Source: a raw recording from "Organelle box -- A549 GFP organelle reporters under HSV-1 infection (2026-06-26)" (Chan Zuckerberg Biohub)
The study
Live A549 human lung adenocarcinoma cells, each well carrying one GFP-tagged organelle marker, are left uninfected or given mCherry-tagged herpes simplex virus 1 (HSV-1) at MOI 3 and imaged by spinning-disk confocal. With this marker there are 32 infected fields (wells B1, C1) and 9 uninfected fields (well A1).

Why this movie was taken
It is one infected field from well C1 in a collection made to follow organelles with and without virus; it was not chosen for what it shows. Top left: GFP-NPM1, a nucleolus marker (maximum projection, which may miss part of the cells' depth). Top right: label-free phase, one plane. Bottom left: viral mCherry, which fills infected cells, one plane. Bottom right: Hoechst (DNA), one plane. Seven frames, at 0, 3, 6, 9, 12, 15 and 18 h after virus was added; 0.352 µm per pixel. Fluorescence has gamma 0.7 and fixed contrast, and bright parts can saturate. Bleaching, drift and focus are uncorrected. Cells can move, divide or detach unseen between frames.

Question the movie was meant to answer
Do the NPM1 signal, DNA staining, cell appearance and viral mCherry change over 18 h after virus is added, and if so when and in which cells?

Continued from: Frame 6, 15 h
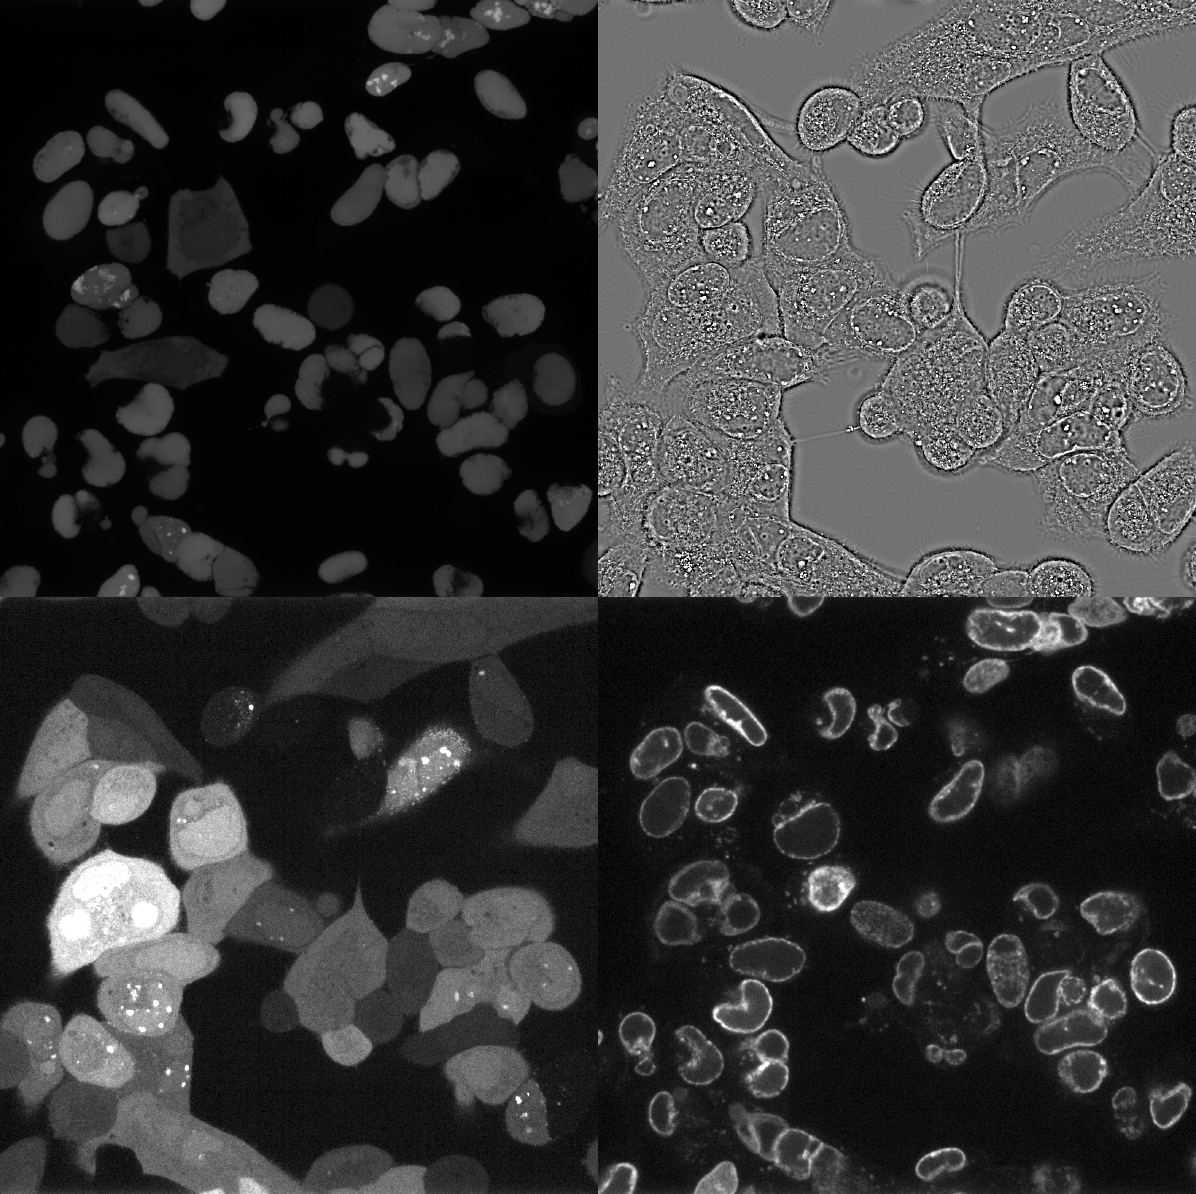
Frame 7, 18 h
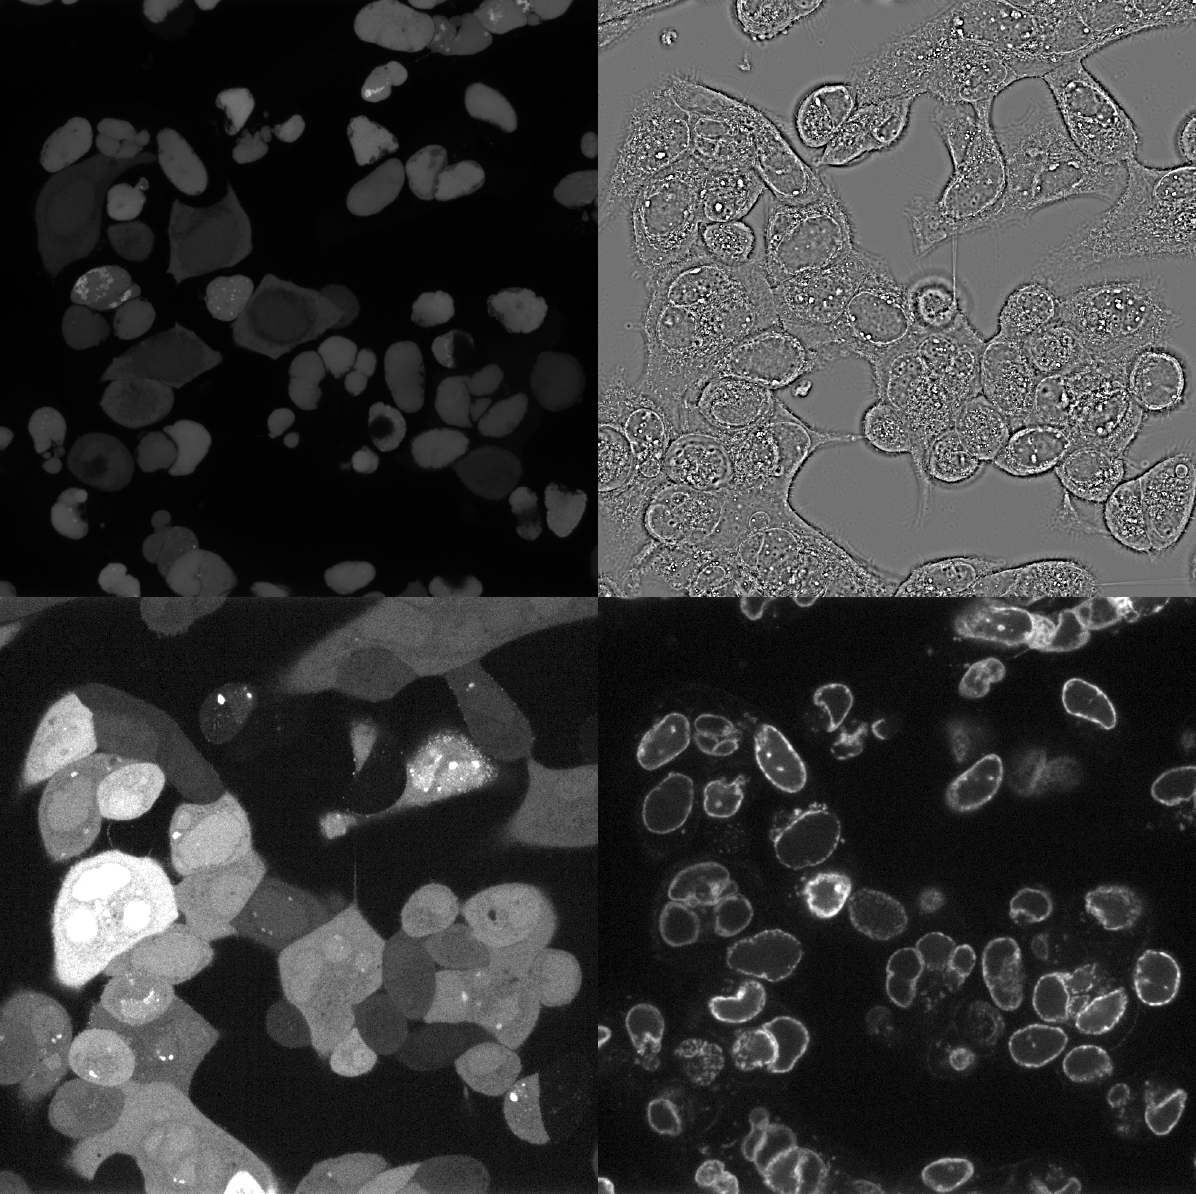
Loss of nuclear confinement is spreading late in infection. In at least five more mCherry-positive cells, NPM1 that was mainly nuclear at 15 h now dimly fills the cell: one at the left, one polygonal cell right of the brightest, two rounded cells below it and one in the lower-right cluster. The rounded cell near the right edge, which had only a dim surround at 15 h, has now nearly evened out between nucleus and cytoplasm.

In the polygonal cell, chromatin moved before NPM1 escaped: its nucleus was already hollow and rimmed at 9 and 12 h, so its granular look at 15 h was probably a plane grazing the nuclear surface, and it is rimmed and beaded again now. Its mCherry is only moderate, and the brightest cell still retains nuclear NPM1 pieces, so reporter level does not predict leakage. Rims persist in most leaking cells, though one nucleus has become coarsely patchy. In other work HSV-1 impairs nuclear pores and then the nuclear envelope (PMC6584977); whether that or altered NPM1 transport acts here is unresolved.

Whole-cell NPM1 alone is not proof of infection: the cell that had it from 0 h has stayed free of mCherry and never showed a nucleus.

The central mCherry-filled body now shows several enclosed nuclei, strengthening the case for fusion. Most cells remain attached.

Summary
HSV-1 replicates in the nucleus, where A549 nucleoli normally concentrate NPM1 in their granular component. At 0 h mCherry was undetectable and about four in five nuclei had strong NPM1-rich nucleoli. At 3 h nucleoli looked rougher and dimmer across many mCherry-negative cells, and reporter was barely detectable in two cells. By 6 h at least six cells were clearly positive, most with Hoechst at the nuclear rim, and the layer had opened into gaps. By 9 h about twenty-five cells were positive, and by 12 h most were, as nucleoli broke up or dispersed and cells in the central cluster probably fused. Expanding replication compartments probably pushed chromatin outward, but no viral DNA or replication protein was labelled. By 15 h NPM1 had escaped the nucleus in at least three cells, and by 18 h in at least five more. Most cells stayed attached, so the movie ends with nuclei profoundly remodelled but without wholesale cell loss.

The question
Yes: all four readouts change. mCherry appears at 3–6 h, spreads by 9–12 h and brightens through 18 h. Nuclei with strong nucleolar NPM1 fall from 82% at 0 h to 59% at 3 h, 40% at 6 h and 5% at 18 h; NPM1 then escapes some nuclei at 15–18 h. Chromatin margination is clear at 6 h and widespread by 12 h. Cells start rounding by 3 h, retract by 6 h, then cluster. From 6 h the losses are greater in mCherry-positive cells, but nucleolar loss starts before reporter is detectable.

Two uninfected fields show the contrast: without mCherry, 87–94% of nuclei still have strong nucleoli at 18 h, widespread Hoechst rims do not appear, NPM1 hardly dims, and the layer closes its gaps as nuclei increase. Bleaching therefore explains little. Two other infected fields, one from another well, follow nearly the same course. The 3 h gaps, cell movement and single-plane DNA still limit which cell changed first.

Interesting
1. NPM1 fills whole cells while Hoechst rims persist. The barrier may leak protein without releasing chromatin, or NPM1 transport may change. I am confident of the redistribution, not the cause. A few uninfected cells, some apparently just divided, also show whole-cell NPM1, but with nucleoli; one nucleus-free cell here has it without mCherry. Co-imaging lamin, an inert nuclear-localised reporter and a membrane-integrity dye would help.

2. Nucleolar loss and chromatin displacement can separate. The nucleus right of the brightest cell loses NPM1 bodies by 9 h but keeps coarse, filled DNA through 12 h; a stronger rim appears by 15 h. Conversely, the brightest cell keeps NPM1 pieces beside hollow chromatin. Viral nucleolar disruption may not require compartment expansion; in other work UL24 alone relocalises NPM1 (PMC3019417). Confidence is moderate, given tracking and single-plane DNA. Frequent z-stacks with labelled ICP8, with and without a viral polymerase inhibitor, would test it.

3. Bordered cells in the central cluster at 9 h share one mCherry-filled body at 12 h, which encloses several nuclei by 18 h, suggesting fusion. Confidence is moderate because overlap is possible. Mixing differently labelled cells and blocking viral gB or gH would test it.

